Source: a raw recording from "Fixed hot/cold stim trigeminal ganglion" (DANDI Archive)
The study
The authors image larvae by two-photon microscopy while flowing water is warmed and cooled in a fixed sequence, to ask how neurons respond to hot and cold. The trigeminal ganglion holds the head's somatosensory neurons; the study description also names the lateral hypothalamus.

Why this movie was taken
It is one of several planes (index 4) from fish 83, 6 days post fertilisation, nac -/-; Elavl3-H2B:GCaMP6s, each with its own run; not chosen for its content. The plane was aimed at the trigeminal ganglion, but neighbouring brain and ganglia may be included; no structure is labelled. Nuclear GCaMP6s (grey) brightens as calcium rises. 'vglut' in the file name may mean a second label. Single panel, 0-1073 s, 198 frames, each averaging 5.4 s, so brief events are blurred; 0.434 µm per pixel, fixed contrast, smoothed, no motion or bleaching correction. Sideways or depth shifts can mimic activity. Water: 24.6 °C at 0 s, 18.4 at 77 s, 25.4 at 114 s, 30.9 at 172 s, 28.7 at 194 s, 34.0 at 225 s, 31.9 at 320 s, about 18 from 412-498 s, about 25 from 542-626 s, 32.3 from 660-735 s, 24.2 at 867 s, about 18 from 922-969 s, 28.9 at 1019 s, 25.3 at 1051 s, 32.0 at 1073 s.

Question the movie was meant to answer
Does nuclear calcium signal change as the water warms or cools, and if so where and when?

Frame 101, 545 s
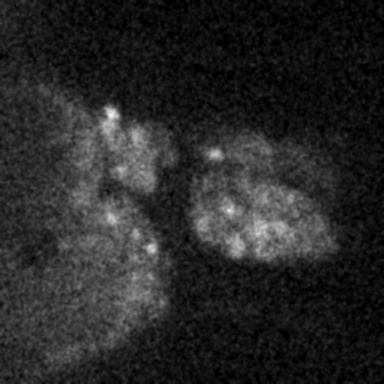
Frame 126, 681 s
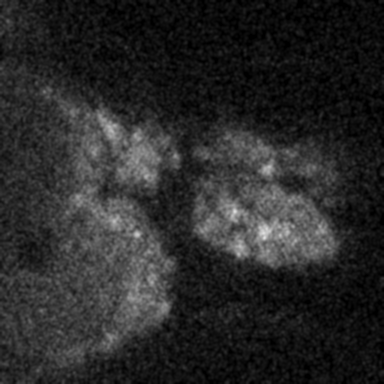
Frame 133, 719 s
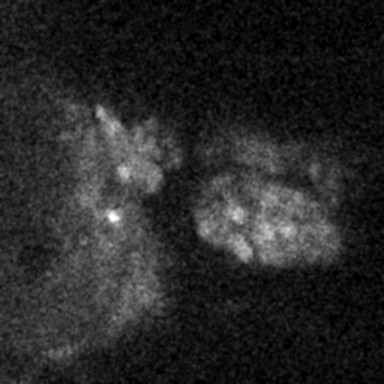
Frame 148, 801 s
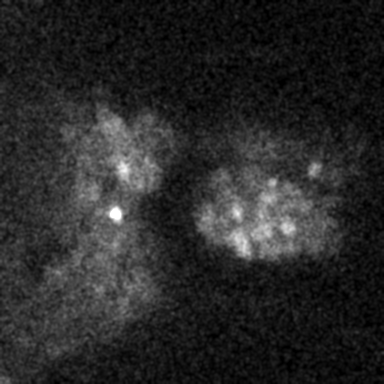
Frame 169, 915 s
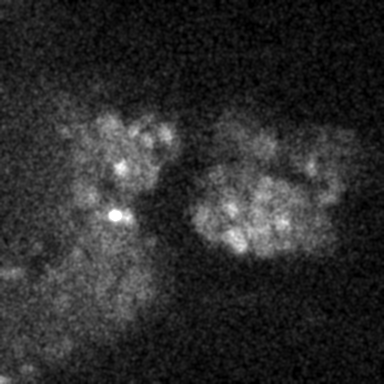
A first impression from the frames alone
Possible post-cold rebound neuron: bright only on rewarming from a held 18 °C. Seen: a compact nucleus at practically the same place is bright at 545-550 s (gone by 566 s) and very bright at 1008 s (lost by 1024 s), after the two cold holds. It is not seen at 120 s, when the water also rewarmed to about 25 °C and the layer and tapered ganglion looked similar, nor at 180, 577, 670 or 681 s with comparable anatomy. Inference: the anatomy alone does not bring it up. It may need a preceding cold hold, as in a cold-off rebound or a sensor of warming from an adapted cold state. Two occurrences only, both near a depth change.

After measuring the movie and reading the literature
Two cells flash on rewarming after held cold
In one fish larva, two nuclei beside a head ganglion, each seen in a separate recording, brightened for about 20-40 seconds at both rewarmings from a held 18 °C and not after a brief dip to 18 °C, but whether the length of the cold is the cause was not tested.

Untested first: no recording varied the length or order of the cold, no z-stack fixes depth, and no second fish shows the effect. What follows rests on 2 cells in one larva, both chosen for their pattern.

The first reader saw a compact nucleus beside a tapered ganglion shine after two cold holds. The observation holds. After registration the site agrees between events to a few pixels [7]; the signal rises from about 0.009 to 0.079 at 545 s and to 0.112 at 1008 s [12], 11 and 18 baseline standard deviations [31].

The main danger was focus. Temperature moves the tissue in depth, and both flashes fall on such moves [7]. The rest of the image served as a depth gauge. Frames as similar to both flashes as the least similar pair of flashes are to each other include 108-141 s, 571-599 s, 659-702 s and 1034-1051 s, and there the nucleus is near background [18]. The criterion is lenient, so a very thin focal window is unlikely rather than excluded.

A second run strengthens the case. In plane 1 of the same fish another nucleus is bright at 533-561 s and from 1002 s, fading by about 1040 s [19, 21]. It is dark after the dip at closely matched depth, dark during warming to 31 °C and at 32 °C, and begins to brighten from nearly the depth of the flash [21, 31]. In all, 4 of 4 rewarmings from held cold are bright and 2 of 2 from the dip are not. Planes 0 and 5 and two other fish, one plane each, gave no clean case [17, 19, 20].

Neither final temperature nor rewarming rate alone explains this: the dip also returned to 25 °C, at a rate between those of the two effective rewarmings. A response enlarged by held cold fits best. That is inference, and some measurements oppose it. The main cell also rose weakly (z up to 4.8) on warming to 31 °C without a hold [31], so it may be a graded warming cell. A reverse search found a similar number of regions with the opposite preference [31], so no population effect is claimed. The dip came early, whereas the holds followed heat. Activity during the holds cannot be judged, since the plane was elsewhere [19]. Averaging over 5.4 s blurs onsets but would not make such a spot twice at one site.

The record has no results [22] and no paper was found [23, 24, 26, 27, 35]. The nearest paper opened describes transient thermal responses in flies, largely independent of baseline [32]; worm AFD warming responses depend on cultivation temperature [38]. What remains as new is a possible need for a minute of cold, in 2 zebrafish cells.

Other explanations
1. A bright nucleus carried into focus by temperature-driven depth shifts (about 0.08). For: the plane moves with temperature and both events fall on depth transitions [7]; the depth floor is lenient. Against: matched dark frames [18, 21]. A very thin z-window is not strictly excluded for the main cell.

2. An ordinary, graded warming-ON cell without special need of a hold (about 0.2; higher for the main cell). For: the main-cell rise at 169-185 s [12, 31]. Against: the plane-1 cell is dark in depth-matched warming to 31 and 32 °C [21], and both are silent after the dip.

3. A cold-activated cell already active in the hold and revealed or decaying on rewarming (about 0.07). For: the hold is at unmatched depth, so activity there is not testable [19]. Against: the plane-1 onset from dark at 20.7-23.1 °C [21]; both cells brighter at about 28.6 than at 25 °C [19].

4. Run order, prior heat (holds follow about 32 °C), rewarming size (third 18.9 to 28.5 °C; the second, to 25 °C, matches the dip), or a flow or valve event (about 0.12). Order and flow not testable here.

5. Spontaneous firing or noise (about 0.03). The two runs coincide within about 5 s, though the cells were picked for this.

Processing: each frame averages 13 raw frames (5.4 s), so onsets are uncertain by a frame and partial brightness in f99 and f185 could mix two depths within a frame. Averaging, smoothing, fixed contrast and gamma (inverted before measuring) would not make a spot of 11-18 baseline SD at one site twice. There is no projection, and the movie covers nearly the whole raw run (2574 of 2576 frames). Within-frame motion cannot be checked without the raw file.

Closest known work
Nearest: PMC10624821 (opened, passages, [32]). Drosophila second-order thermosensory neurons fire transiently at heating or cooling onset, largely independently of baseline temperature; it cites ON/OFF cells at onset or offset of a thermal step. Same: phasic response to temperature change. Differs: insect; no dependence on a preceding cold hold in the passages read. Left as new: the apparent difference between held and brief cold, in 2 cells of one zebrafish.

PMC5142811 (opened, passages, [38]): C. elegans AFD nuclear-calcium responses to warming depend on cultivation temperature. Same: warming response set by thermal history. Differs: long cultivation, not a minute-scale hold; worm.

PMC4843090 (opened, passages, [37]): review of insect cold, warm and cold-warm cells; no rebound after a cold hold in the passages returned.

PMC12151342 (opened, word search, [33]): zebrafish thermal processing; only reference-list text returned.

PMC9946826 (opened, word search, [34]): mouse cortical warm and cool cells; no rebound passage returned.

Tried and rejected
- Local-contrast and z traces gave the same time course [7, 12, 31].
- A depth similarity using one peak frame per episode left no matched plane-1 control frames after the dip [19]. Redone with disjoint regions, all bright frames and a lower floor (cross-episode minimum 0.838), it gave many; the dip frames f21-26 reach 0.94-0.95 to both episodes, above the cross-episode median 0.918 [21].
- Search for spots bright at rewarmings 2 and 3 but not 1 [31]: 3 regions in the main movie (this cell; (137,132), near a cell also bright in the cold [17]; (134,235), near a spot also bright at 660-735 s [17]) and 1 in plane 1. The reverse search gave 2 and 3, not examined further.
- A second plane-1 spot near (218,127) lights late in the run [20] but also in heat (0.08-0.10 at 234-239 and 686-724 s) [21]; rejected.
- Fish 49 (222,199) tracks depth in a brightening ring [19, 20]; fish 53 (175,173) is bright at other times [19]; both rejected.

